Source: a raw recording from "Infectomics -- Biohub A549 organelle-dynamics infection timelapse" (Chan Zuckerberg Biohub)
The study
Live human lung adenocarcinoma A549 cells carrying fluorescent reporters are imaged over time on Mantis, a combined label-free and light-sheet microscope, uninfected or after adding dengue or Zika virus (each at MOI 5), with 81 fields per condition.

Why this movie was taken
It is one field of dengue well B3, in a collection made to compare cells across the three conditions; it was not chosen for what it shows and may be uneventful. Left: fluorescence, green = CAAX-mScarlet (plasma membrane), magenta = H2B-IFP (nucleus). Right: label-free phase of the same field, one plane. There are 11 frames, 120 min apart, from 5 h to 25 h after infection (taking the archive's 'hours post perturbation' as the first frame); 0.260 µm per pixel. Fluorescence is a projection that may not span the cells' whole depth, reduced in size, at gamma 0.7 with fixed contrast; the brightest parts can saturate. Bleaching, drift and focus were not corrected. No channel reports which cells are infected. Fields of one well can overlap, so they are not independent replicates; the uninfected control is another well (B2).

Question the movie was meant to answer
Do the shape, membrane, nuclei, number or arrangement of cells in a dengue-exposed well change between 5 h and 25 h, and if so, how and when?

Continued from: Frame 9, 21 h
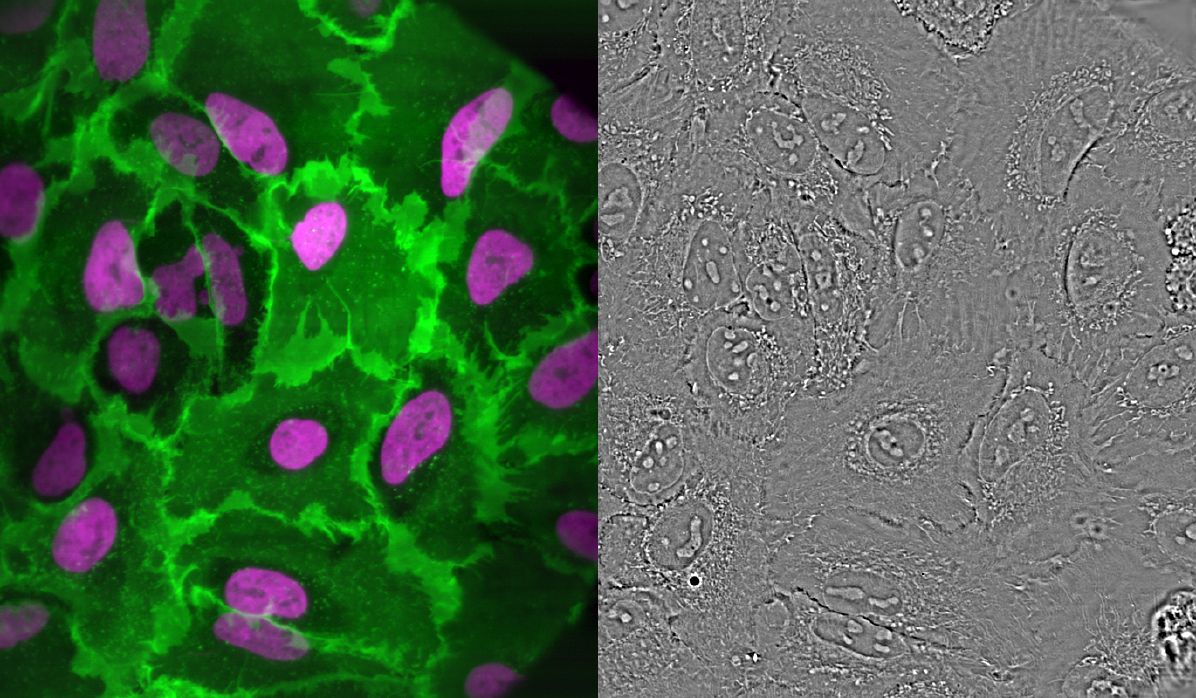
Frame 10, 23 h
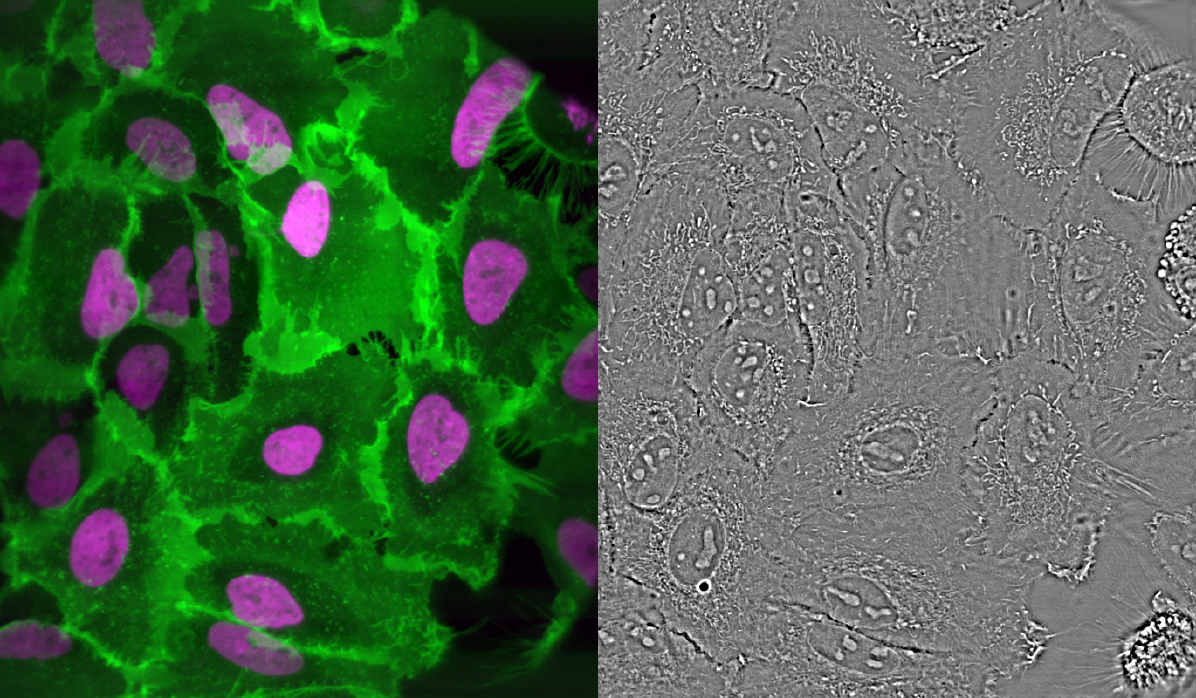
Cells on the right side are now letting go of their surroundings while the central sheet holds. At the upper right edge, a cell that was flat at 21 h has rounded up amid long, radial CAAX-positive retraction fibres. Its H2B is in irregular clumps, so it is probably entering mitosis, though it is cut off by the field edge.

At lower right, the sheet has drawn back, baring substrate, and the nucleus at the bottom edge there is no longer in view. The granular body beside it remains compact, ringed by short fibres and without clear H2B. That persistence makes dying or detaching somewhat likelier than mitosis, but neither is shown.

In the post-mitotic pair, the lobed nucleus has become smoother, so much of its lobing was reversible. The two H2B bodies seen since 17 h have not merged back; both now look round and detached, one beside each nucleus, which favours micronuclei and missegregation over folds of the nuclei.

The arced overlap between the right-hand daughter and the bright cell below has shrunk, and fibre-bridged slits have opened nearby. The daughter still trails its chromatin stub. These changes are local; none can be assigned to dengue.

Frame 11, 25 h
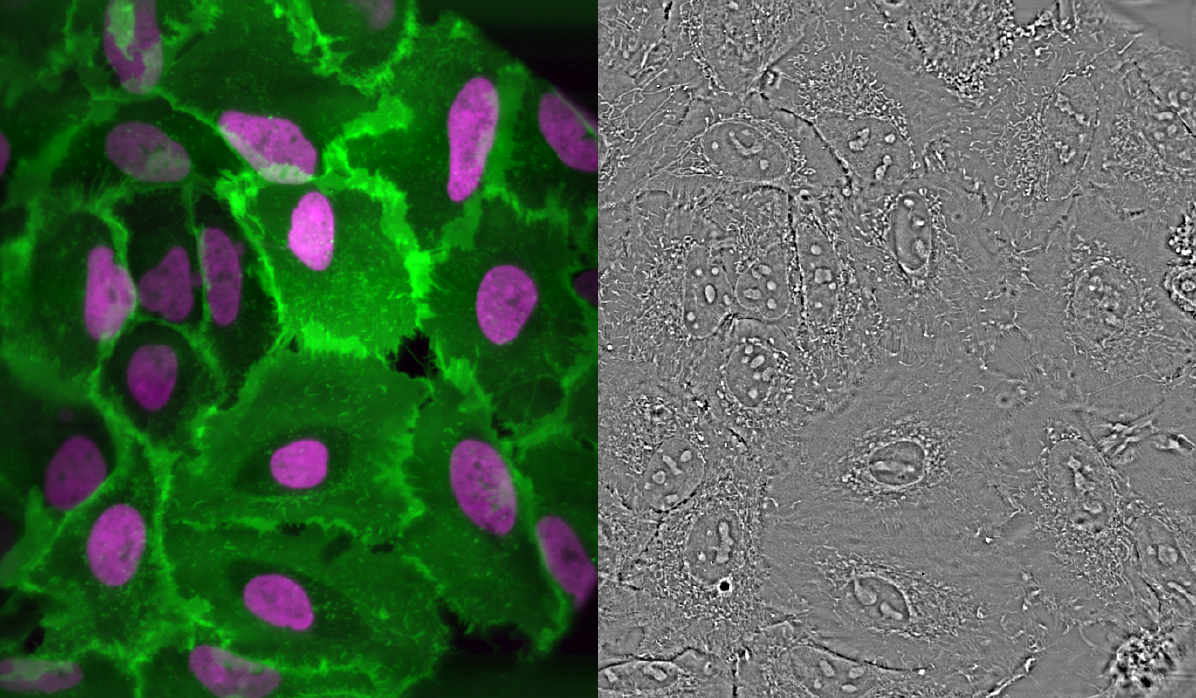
The rounded cell at the upper right edge has probably completed mitosis and re-spread. Its clumped chromatin and radial fibres are gone; a flat cell with a smooth nucleus and nucleoli covers the space. Any sister would lie outside the field, and a neighbour moving in is possible.

The sheet has also recovered at lower right, where a cell has crawled outward over much of the bare substrate. In the lower group, the two abutting nuclei have moved apart as crowding eases. The right-hand daughter of the 7–9 h division has contracted into a squarer outline, its broad overlaps narrowing, and its nucleus still carries the chromatin stub. The slits at its lower margin have given way to one fibre-bridged gap, probably a local loss of contact under tension. The post-mitotic nuclei keep rounding out, but both H2B bodies remain, about as bright as at 17 h; lasting eight hours, they are probably micronuclei, though nothing labels their envelopes.

The lower-right granular body persists and may be dying. Granular material at the right edge has been in view since 9 h, for part of that time around an intact dim nucleus, so granularity alone does not show death. By 25 h dividing and re-adhering still dominate. Without an infection reporter, this cannot exclude dengue replication or subtle effects.

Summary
A549 cells form a loose epithelial sheet whose lamellae push out, overlap and retract on actin, while dividing cells partly round up and then re-adhere. At 5 h the cells were healthy-looking, with many spiky borders and bare gaps, which merged at 7 h. By 11–13 h migration and spreading had closed most of this space.

The bright central cell divided between 7 and 9 h. Its daughters were flat by 11 h but stayed joined by a chromatin bridge, traced over about 27 µm at 11 h and 50 µm at 15 h and reduced to stubs from 17 h. At 15 h a cell between them was caught in mitosis while another at the top edge was probably dividing. By 17 h four decondensed nuclei occupied that region, two with small H2B bodies beside them that lasted to 25 h. Nuclei deformed at 19 h partly recovered by 21–25 h. A cell at the upper right edge rounded at 23 h and had probably re-spread by 25 h. Gaps kept opening and mostly closing; a compact granular body at lower right, seen from 21 h, may be dying.

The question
The movie answers the descriptive part partly. Shape and arrangement changed: spiky, gapped cells (5–7 h) became a more continuous sheet (11–13 h), followed by local gaps, crowding and neighbour exchange (15–25 h). Nuclei changed mainly through division (7–9 h, 15–17 h), its errors, and reversible deformation. Divisions added cells, but movement across the field edges prevents a reliable net count, and nuclei in view (roughly 20–27) did not rise steadily. Membrane signal shifted with overlap and spreading, with no general blebbing or detachment. H2B faded by about half, as it did in uninfected fields, so this is probably bleaching.

It does not answer whether dengue caused any of this. Infection is unmarked and the control is another well. Uninfected fields also showed gap closure, mitotic rounding on retraction fibres, lobed nuclei, small H2B bodies and chromatin necks or threads, so none of these is specific to dengue, though their rates were not compared. 25 h may precede visible damage.

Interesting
1. *Chromatin bridges (9 h; 11–25 h).* An H2B thread joined the daughters of the 7–9 h division, and a fainter one joined two lower neighbours at 9 h. The daughters' crawling probably stretched theirs until it broke at 15–17 h. The thread is clear; breakage is likely but the middle could have left the projected depth. Faster 3D imaging with a DNA-damage reporter and myosin inhibition would test it.

2. *Lobing and H2B bodies after mitosis (17–25 h).* Two post-mitotic nuclei were lobed or waisted, then rounder, while two small H2B bodies persisted beside them. They are probably micronuclei; a tiny speck off the metaphase cluster at 15 h could be a source. Lamin and centromere markers, counted in control and dengue wells, would test it.

3. *Several round nucleoli after division (17–25 h).* Post-mitotic nuclei, and one daughter of the earlier division, show several round nucleoli, whereas many others show fewer, elongated ones. Slow nucleolar fusion in G1 could explain this, but one phase plane may miss nucleoli. A nucleolar reporter with a cell-cycle marker would time fusion.

4. *Overlapping lamellae (11 h onward).* Broad CAAX bands narrow and shift, probably because cells slide over one another rather than form fixed junctions. I am fairly confident of overlap, less so of weak junctions. Mosaic membrane labels and E-cadherin imaging, with Rac or myosin inhibition, would test this.

